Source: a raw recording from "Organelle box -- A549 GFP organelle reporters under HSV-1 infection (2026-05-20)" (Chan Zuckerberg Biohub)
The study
Live A549 human lung adenocarcinoma cells, each well carrying one GFP-tagged organelle marker, are left uninfected or infected with mCherry-tagged herpes simplex virus 1 at MOI 3 and imaged on a spinning-disk confocal every 3 h.

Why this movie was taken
It is one of many fields in a collection comparing organelle reporters with and without infection; nobody chose it for what it shows. This is an uninfected control field, well D4. Top left: GFP-tagged EEA1, a marker for early endosomes (maximum projection, which may not span the cells' whole depth). Top right: label-free phase, one plane, reconstructed from brightfield. Bottom left: the virus's mCherry channel, one plane, the signal that fills infected cells. Bottom right: Hoechst (DNA), one plane. Seven frames, 0 to 18 h after virus was added to the infected wells; later frames had no cells in focus and were cut. 0.349 µm per pixel. Fluorescence is shown at gamma 0.7 with fixed contrast; the brightest parts can saturate. Bleaching, drift and focus are uncorrected. Cells can move, divide or detach unseen between frames. Fields of one well may overlap and are not independent replicates.

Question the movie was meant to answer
Without virus, how do the EEA1 signal, the cells and their nuclei look over 18 h, and does anything change, as a baseline for the infected wells?

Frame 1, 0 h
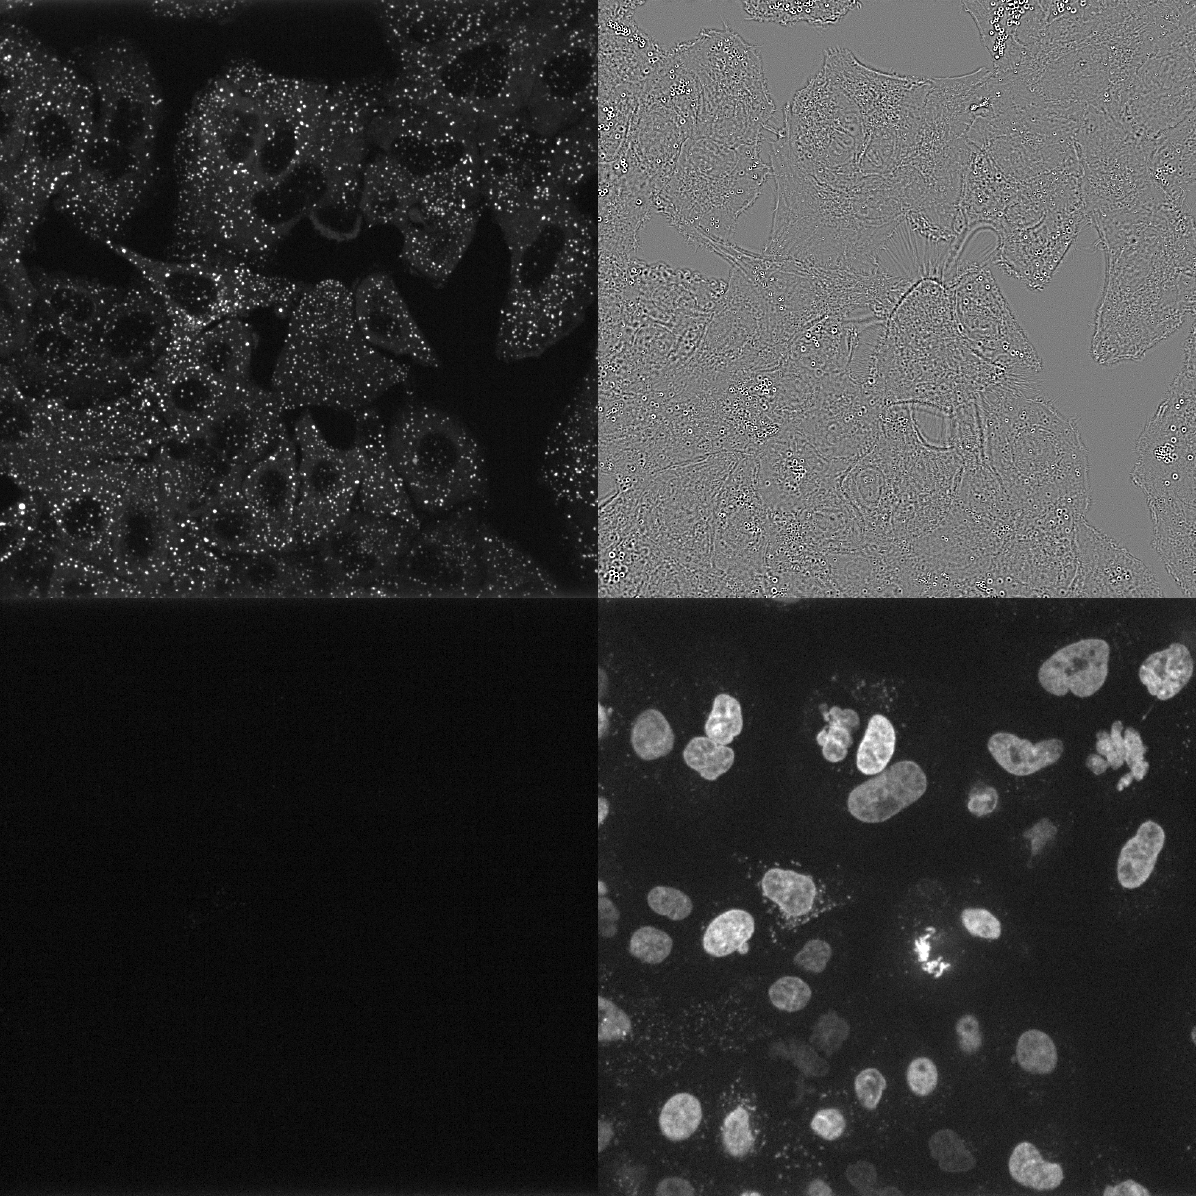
A549 cells, a lung carcinoma line of alveolar epithelial type, are growing here as a patchy sheet without virus. EEA1 is known to cycle between cytosol and early endosomes, where Rab5-GTP and the lipid PI3P recruit it to tether vesicles for fusion (PMC12162657). Its puncta therefore report where incoming cargo is being sorted toward recycling or degradation. HSV-1 enters some cell types by endocytosis (PMC7002311) and remodels membranes, so this field shows how much the endosomes and nuclei vary without it.

At the start, the endosomes are dispersed: nearly every cell carries many separate EEA1 puncta over a faint, probably cytosolic, haze that nuclei exclude. Dots over nuclei probably lie above or below them, given the projection. The mCherry channel is essentially empty, as expected.

Cells are cycling. One central cell has condensed, irregularly arranged chromosomes and no nucleus-shaped gap in its EEA1 signal, so its nuclear envelope has probably broken down. It looks like prometaphase, its EEA1 puncta are still scattered through the cytoplasm, and fine fibres beside it in phase may be retraction fibres. Several interphase nuclei are already lobed or fragmented. From the neighbour of the most lobed one, at the right, a thin DNA thread runs toward it, probably a chromatin bridge left by a faulty division, so irregular nuclei alone cannot signify infection. Cytoplasmic Hoechst specks around some nuclei could be dye in lysosomes, mitochondrial DNA or contamination.

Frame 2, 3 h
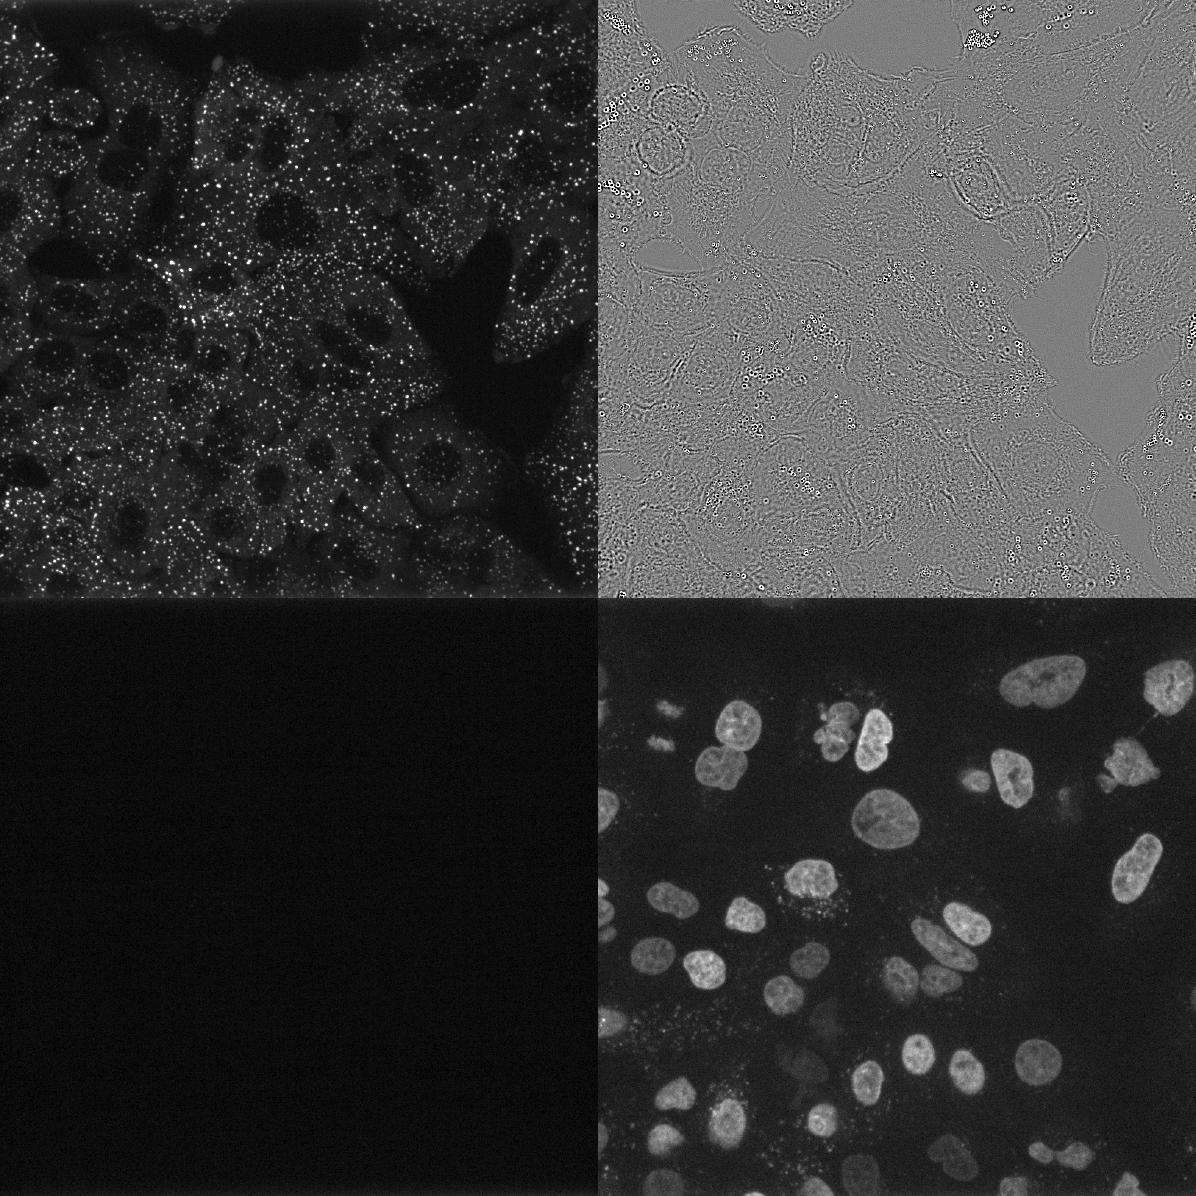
The sheet is proliferating, and the endosomes are still dispersed as it does. At the upper left, a cell that had an interphase nucleus at 0 h is now finishing division: two small, compact chromatin masses sit in two rounded, adjoining daughters, in late anaphase or telophase. EEA1 puncta are present in both daughters, so both have probably inherited early endosomes.

The central prometaphase cell's condensed chromosomes are gone, and three dim interphase nuclei lie there instead. The two smaller ones sit side by side and match in size and Hoechst brightness, so they are probably its daughters. The third, larger and elongated, probably belongs to a cell whose nucleus was out of plane at 0 h, where a faint Hoechst patch lay under a dome of EEA1 signal; a three-way division is less likely but not excluded. On the left, two large nuclei have each been replaced by a pair of smaller ones, suggesting two more divisions unseen between frames.

The lobed nucleus at the right has become more compact, beside a small satellite body. The thin DNA thread still runs toward its neighbour, which strengthens the idea of a chromatin bridge from a faulty division. Cells have also spread over the gaps, cutting the bare area from about 16% to 9% of the field, while a small gap opened at the left. The mCherry channel stays empty.

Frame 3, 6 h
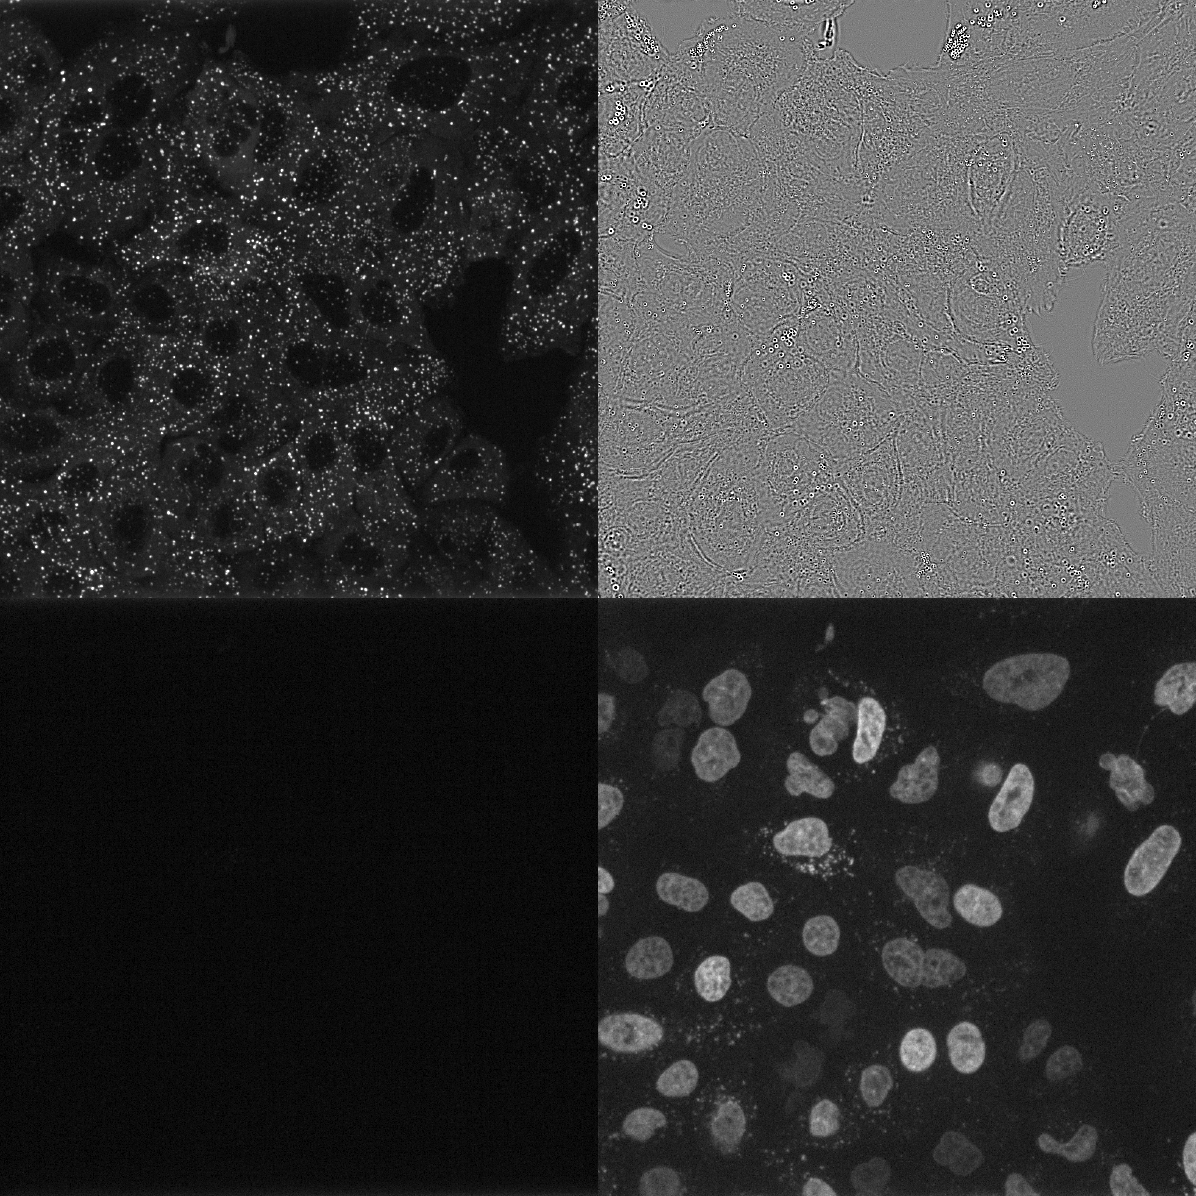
The uninfected sheet keeps proliferating, with at least two more divisions probably completed unseen. A large central nucleus has been replaced by two irregular, indented ones, and the round nucleus beside the central gap by two small, faint ones. In each case EEA1 now surrounds two nuclear gaps instead of one.

The two daughters caught late in mitosis at 3 h have flattened, and their compact chromatin has expanded into larger, dim nuclei, probably because the envelopes reformed and chromatin decondensed. Their faintness may partly reflect lying out of the Hoechst plane. EEA1 puncta fill the surrounding cytoplasm, so an early endosome population persists through mitotic exit.

The lobed nucleus still trails its thin DNA thread, so this probable chromatin bridge has lasted at least 6 h. The new indented pair adds to the irregular nuclei present without virus.

Cells have nearly closed the small left gap and advanced into the upper central one. EEA1 puncta remain dispersed, without clear clustering across the sheet, and mCherry remains absent.

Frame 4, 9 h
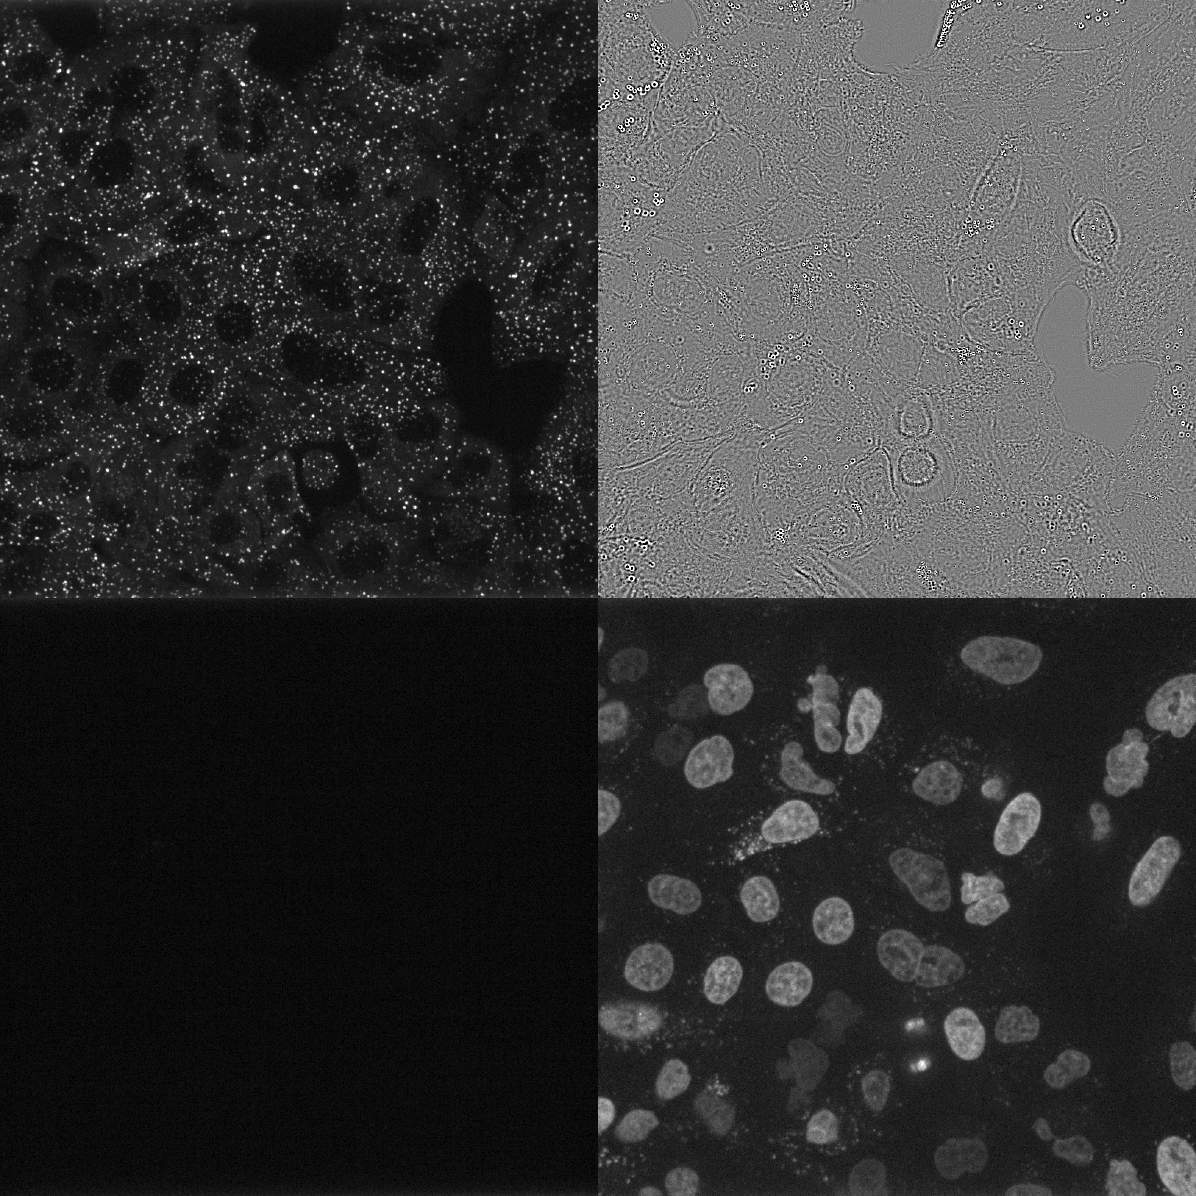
The control sheet is still dividing and filling space. Below the centre, the left of two neighbouring bright nuclei has been replaced by two small, intensely Hoechst-bright masses in two adjoining rounded cells. This is most likely late anaphase or telophase, with chromatin still condensed and the rounded cells pulled back from their neighbours. The masses are small enough that apoptotic condensation remains possible. EEA1 puncta persist in the lower rounded cell.

Nearer the gap, one smooth nucleus has become two crumpled, abutting ones, probably new daughters whose nuclei are still re-expanding. The small, faint pair seen at 6 h has separated and enlarged, supporting that division. The probable chromatin bridge is shorter but still visible, so it has lasted at least 9 h.

One cell's cytoplasmic Hoechst specks have gathered into a tail beside its nucleus, which favours organelles such as lysosomes over contamination. Cells have filled the gap's lower arm. Elsewhere EEA1 remains dispersed, and mCherry shows no viral signal.

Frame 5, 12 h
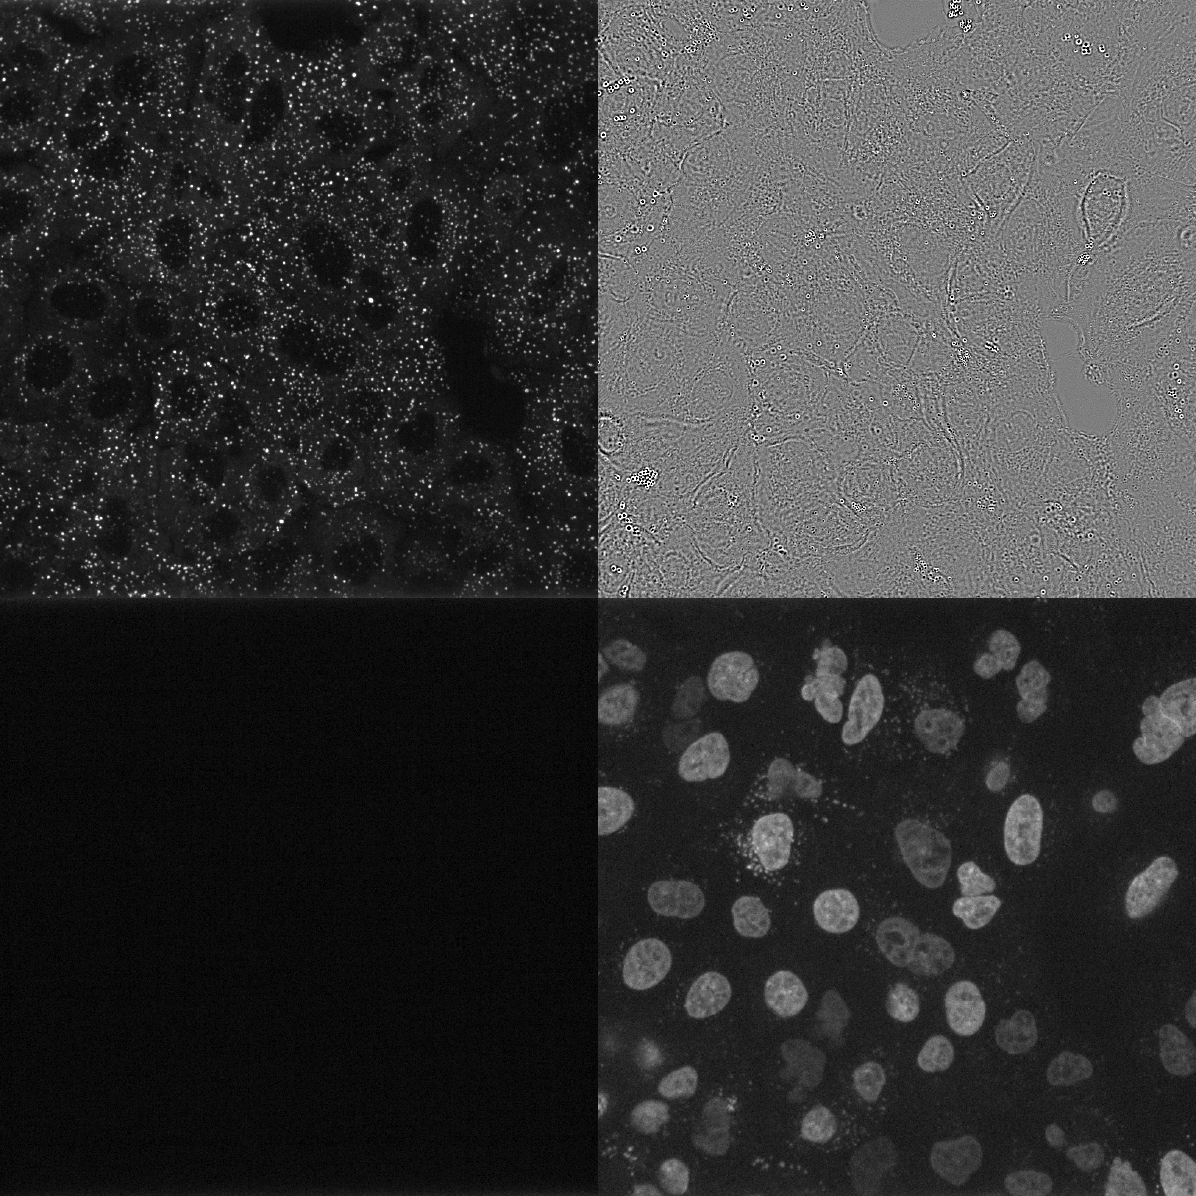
The control cells caught late in mitosis at 9 h have returned to interphase. Their two bright chromatin masses are now two small, round, textured nuclei, farther apart. The clear space around the lower rounded cell has closed as it re-spread among EEA1 puncta. This makes apoptosis unlikely and supports successful division.

Near the top, one large smooth nucleus has been replaced by two smaller, lobed ones, probably daughters of another division unseen between frames. Irregular nuclei are therefore still arising without virus. The crumpled pair near the gap is smoother and separated by a narrow cleft, consistent with nuclear reassembly.

At the right, the lobed nucleus now abuts its neighbour. The probable chromatin bridge is no longer visible, but whether it broke, retracted or is hidden is unclear.

The tail of Hoechst specks has spread around its nucleus, again suggesting mobile organelles. Cells have narrowed the main gap to about 20 µm across and roughly half its 9 h area, and a smaller one persists at the upper edge. EEA1 remains dispersed and mCherry shows no viral signal.

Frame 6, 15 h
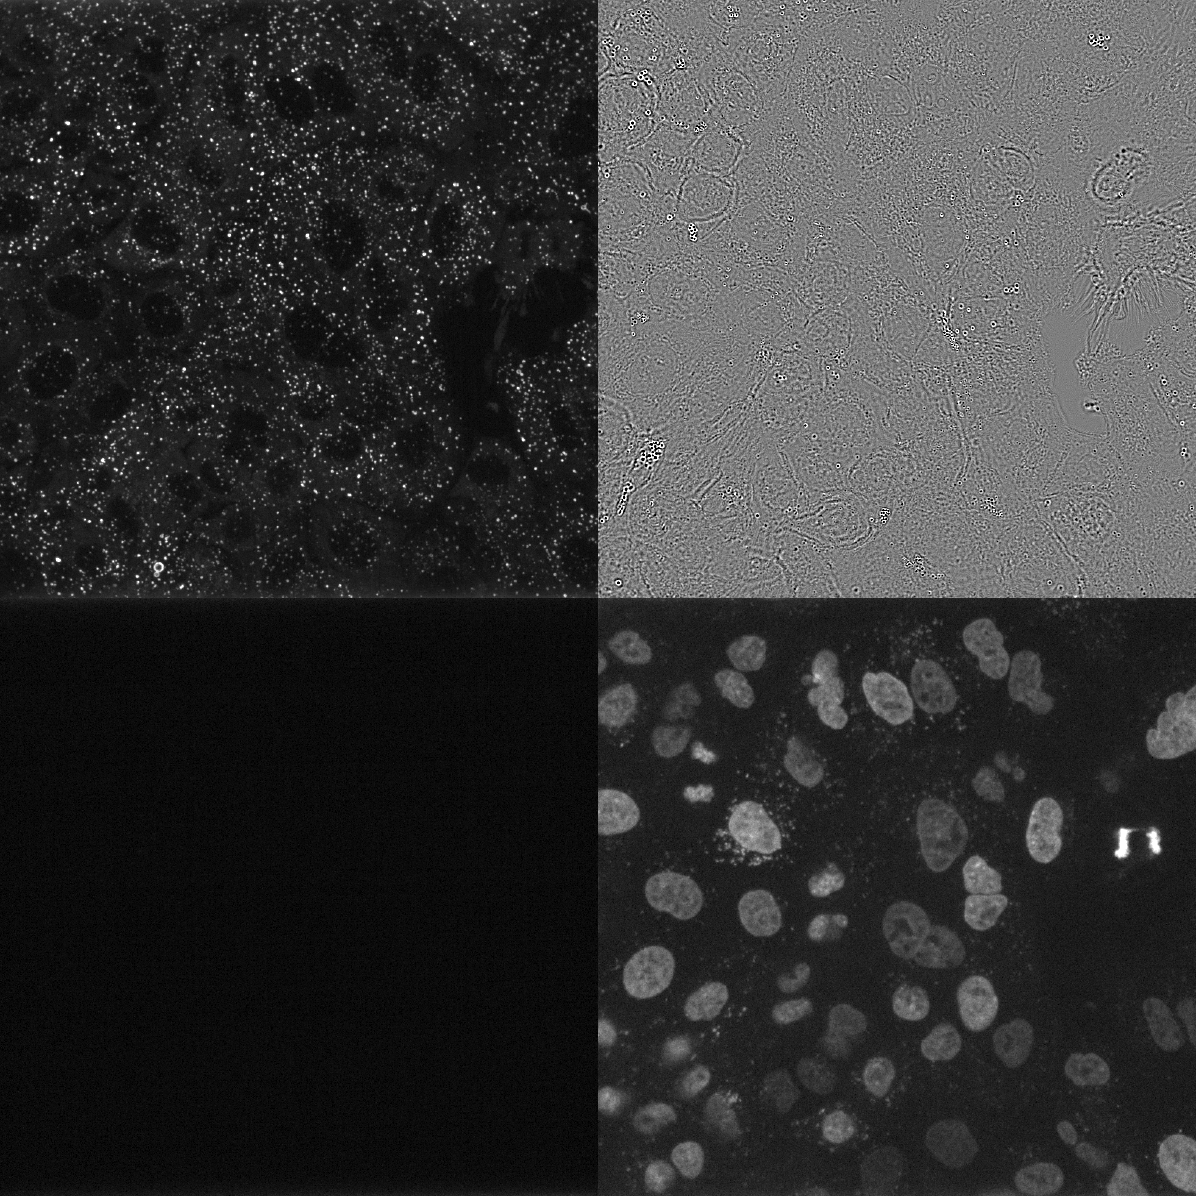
Without virus, the sheet is still proliferating, and one division may be segregating its chromosomes imperfectly. At the gap's edge, an elongated interphase nucleus has become two intensely condensed chromatin plates about 11 µm apart, an anaphase figure. A thin DNA strand reaches between them at one end, probably a chromatin bridge or lagging chromosome arms, which could be one source of the irregular nuclei here. The cell has pulled back and left fibres attached to the substrate, partly reopening the gap. EEA1 puncta are sparse around the plates but persist, with more gathered toward the cell's gap-facing side. Its haze is scarcely brighter than elsewhere in the sheet, so there is no sign that EEA1 has left the endosomes in bulk.

At the upper left, another nucleus has become two compact masses in adjoining rounded cells, in late anaphase or telophase. Three more round nuclei have each been replaced by a smaller pair, probably new daughters.

Near the lower left, EEA1 now outlines a bright ring nearly 3 µm across, probably an enlarged endosome or macropinosome, so an isolated swollen compartment does not require infection. Elsewhere puncta remain dispersed, and mCherry shows no viral signal.

